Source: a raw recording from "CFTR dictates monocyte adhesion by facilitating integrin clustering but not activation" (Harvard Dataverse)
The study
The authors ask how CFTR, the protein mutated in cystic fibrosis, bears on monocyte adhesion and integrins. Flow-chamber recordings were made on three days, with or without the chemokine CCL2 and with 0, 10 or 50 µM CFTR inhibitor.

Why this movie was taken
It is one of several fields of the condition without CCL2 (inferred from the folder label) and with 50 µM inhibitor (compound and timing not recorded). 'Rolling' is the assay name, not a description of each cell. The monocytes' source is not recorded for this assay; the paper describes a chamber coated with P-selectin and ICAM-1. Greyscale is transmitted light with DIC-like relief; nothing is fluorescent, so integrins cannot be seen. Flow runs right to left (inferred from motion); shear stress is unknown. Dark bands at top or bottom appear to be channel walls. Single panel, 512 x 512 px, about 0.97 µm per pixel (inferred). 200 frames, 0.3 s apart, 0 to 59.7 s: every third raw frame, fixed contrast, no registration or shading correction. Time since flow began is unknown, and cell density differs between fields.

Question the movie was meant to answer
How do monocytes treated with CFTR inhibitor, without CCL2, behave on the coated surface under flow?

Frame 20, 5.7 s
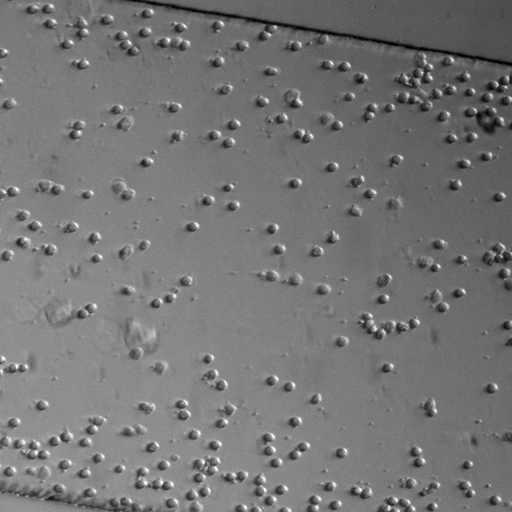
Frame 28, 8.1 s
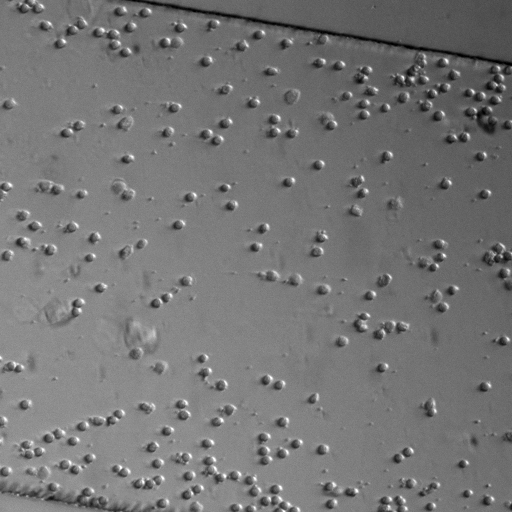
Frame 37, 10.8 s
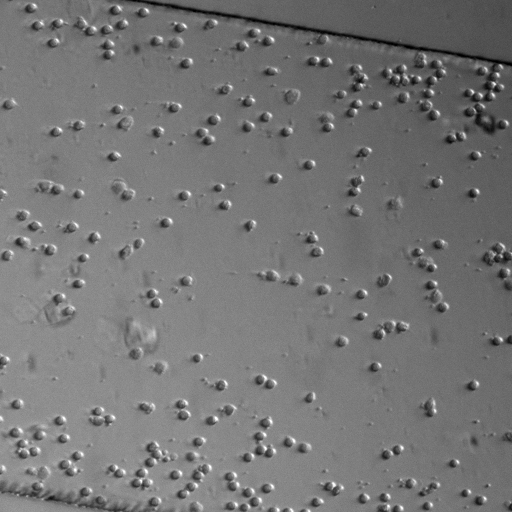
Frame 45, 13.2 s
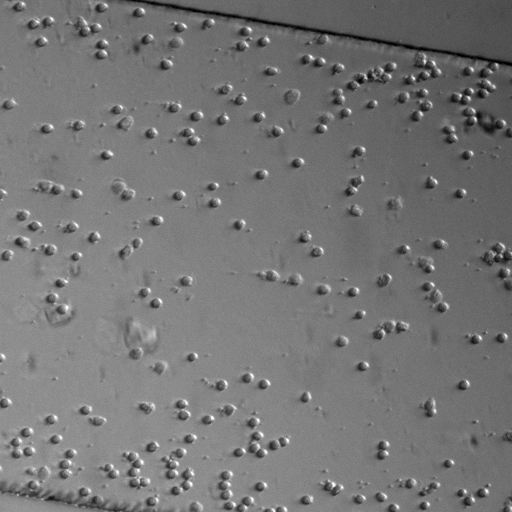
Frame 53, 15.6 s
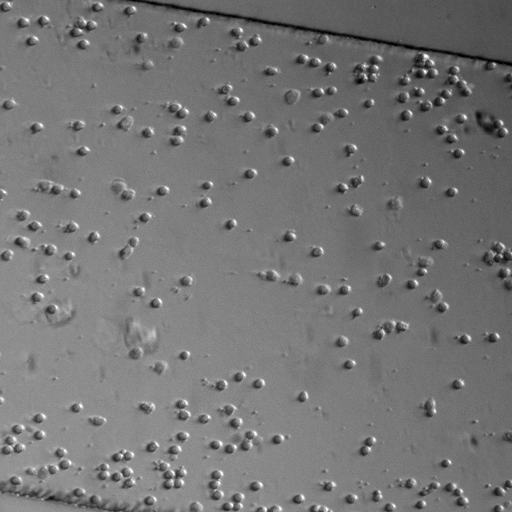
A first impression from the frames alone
One pair of rollers stays together for about 50 s by leapfrogging, then leaves together. Seen: following the close-ups from 5.1 to 49.2 s, what looks like the same two cells travel roughly 180-190 µm with centres about 9-17 µm apart. Each keeps its side: one toward midchannel, one toward the near wall. They take turns leading. One nearly pauses while the other swings past (about 11.7-13.2, 28.8-30.3, 40.2-42.6 and 47.7-49.2 s). Visible gaps open at 23.7 and 42.6 s and then close. My notes follow this pair past the grainy cell to a joint slip at 55.2 s and loss by 55.8 s. This goes against my statement that no lasting cell-cell adhesion is evident: cells with their own paces should drift apart by tens of µm in 40 s. A nearby pair that touches at 10-12 s separates steadily to about 25 µm by 23.7 s, so staying together is not the rule. Inference: a compliant link (a membrane tether or L-selectin-PSGL-1 contacts) or hydrodynamic coupling could make the pair advance around alternating pivots. Two similar cells staying close by chance is the simple alternative.

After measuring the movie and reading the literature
Two rolling monocytes stay touching by swapping lead
One pair of monocytes rolling along a coated surface under flow stayed in or near contact for about 55 seconds and 200 micrometres, turning round each other and swapping the lead about seven times before leaving together; whether they were stuck to each other or only pushed about by flow and neighbours was not tested.

What cannot be decided comes first: no test here shows that the two cells are bound to each other. That needs selectin blockade, a membrane dye, or a flow model with known shear, none of which can be run on these images.

What is seen is one pair of monocytes in one movie. They appear already touching at the trailing edge of a large aggregate within 0.6 s, roll about 200 um and leave together at 55.2-55.8 s. In 149 successive decoded frames their centres are 11.3 px apart on median, 142 of 149 frames lie at 9-14 px, and the maximum is 16.9 px. The lead changes seven times. They turn about each other: 10.5 px apart across the flow when abreast, 3.3 px in the nine frames when most in file (r = -0.83).

The first reader argued that independent cells should drift apart. That is too strong. Virtual uncoupled pairs stay within 17 px along the flow for 36 s in 25-28% of cases, and in about half or more when speeds match. With hard-core repulsion added the figure is 3.4-7.8%, so one or two such pairs among 23 contact windows are expected. What is rarer is staying together with five or more lead changes (0.6-1.4%), and none of 5,984 runs also showed the rotation. Those thresholds were chosen after seeing the pair, and the null lacks hydrodynamics and obstacles.

Other measurements go against a bond. In this movie touching rollers separate as readily as virtual ones (5 of 23 stay 50 frames, 22% versus 32%; 0 of 6 stay 100), although the tracker used there breaks this pair too. Two of three gaps close as the leading cell meets a held cell, and the joint exit could be a knock. Only the inner of the claims on turn-taking survives in part: the near-wall cell is faster when behind, the other is not, and steps are uncorrelated.

Long moving contacts are ordinary: all five other movies have some of 15 s or more, including both without inhibitor. Of 110 lasting 18 s, 46 show the rotation-like correlation and 25 change lead at least twice, counted separately and partly favoured by the selection. The complete pattern was not searched for there. Nothing links it to CFTR inhibition.

The source paper could not be opened. The nearest paper opened, PMC5437312, describes rolling doublets of neutrophils held by a mutant L-selectin; only the lead-swapping motion of one monocyte pair is left as new. A loose adhesive doublet is the likeliest reading, at about even odds against flow coupling and collisions.

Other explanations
1) Short-range hydrodynamic coupling plus collisions and re-gathering at held cells, no bond (about 30%): fits co-motion, two of three gap closures and possibly the joint exit; shear unknown, not modelled. Less natural for seven reorientations at constant distance in open field. 2) Chance co-travel of two similar rollers with repulsion (about 15%): staying near is expected once or twice per movie (a check rate, a check windows); rotation with many lead changes was not reproduced (0 of 5,984), but the criterion was post hoc. 3) Identity swap or a replaced cell (about 5%): no third cell is close during frames 12-142 of the open run; a swap within the pair would alter only the lead count; 184-185 leaves the internal order open. 4) Shared patches of coating making both pause together: not tested; uncorrelated steps (r = 0.04) speak mildly against it.

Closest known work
Nearest: PMC5437312 (opened at passages): rolling clusters, mostly doublets and triplets, unstable and L-selectin dependent, in mice with a bond-prolonging L-selectin mutant; most wild-type neutrophils rolled singly. Same: rolling doublets. Different: neutrophils in venules, mutant selectin; lead exchange not described in the passages read. Left as new: only the lead-swapping, rotating motion of one monocyte pair in vitro. PMC6527602 (review, passages): L-selectin-PSGL-1 secondary tethering of human monocytes, citing Lim 1998 (not opened); capture of bystanders, not a persistent pair. PMC4928115 (passages): load-bearing tethers of 2-30 um and forward microjumps in single neutrophils on P-selectin; would explain single-cell hops. PMC3281875 (abstract only): local shear around an adherent cell affects cell-cell interaction; bears on the hydrodynamic rival. PMC13685610 (passages): related later work on integrin clustering; no doublets found. Older flow-chamber papers on leukocyte-leukocyte contact and multiparticle rolling were searched for but not retrieved.

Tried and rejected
Generic tracker broke this pair (longest fragment 28.5 s), so it fails as a full-length positive control and durations elsewhere are both incomplete and open to swaps. A joint two-cell tracker was used instead; early versions failed (stopped at frame 44; jumped to the held grainy cell after frame 160). Later tracking past 160 stopped, so that part is by eye. Mean squared relative displacement levels off (32 to 129 px2 from 5 to 80 frames; random pairs 14 to 714) but the ratio is not rare (11-28%), so it is not used as evidence. Lateral wobble versus singles (3.6 and 4.6 px versus 1.0) is confounded by the curved, slanted path. Pause-predicts-hop: not supported frame to frame, partial by lead position. Excerpting: a single focal plane and 2-D projection hide height and any thin link; every-third-frame sampling can hide fast swaps and miscount lead changes. None can produce two cells co-travelling 200 um; there is no averaging, and no registration was applied (held cells stay in place).

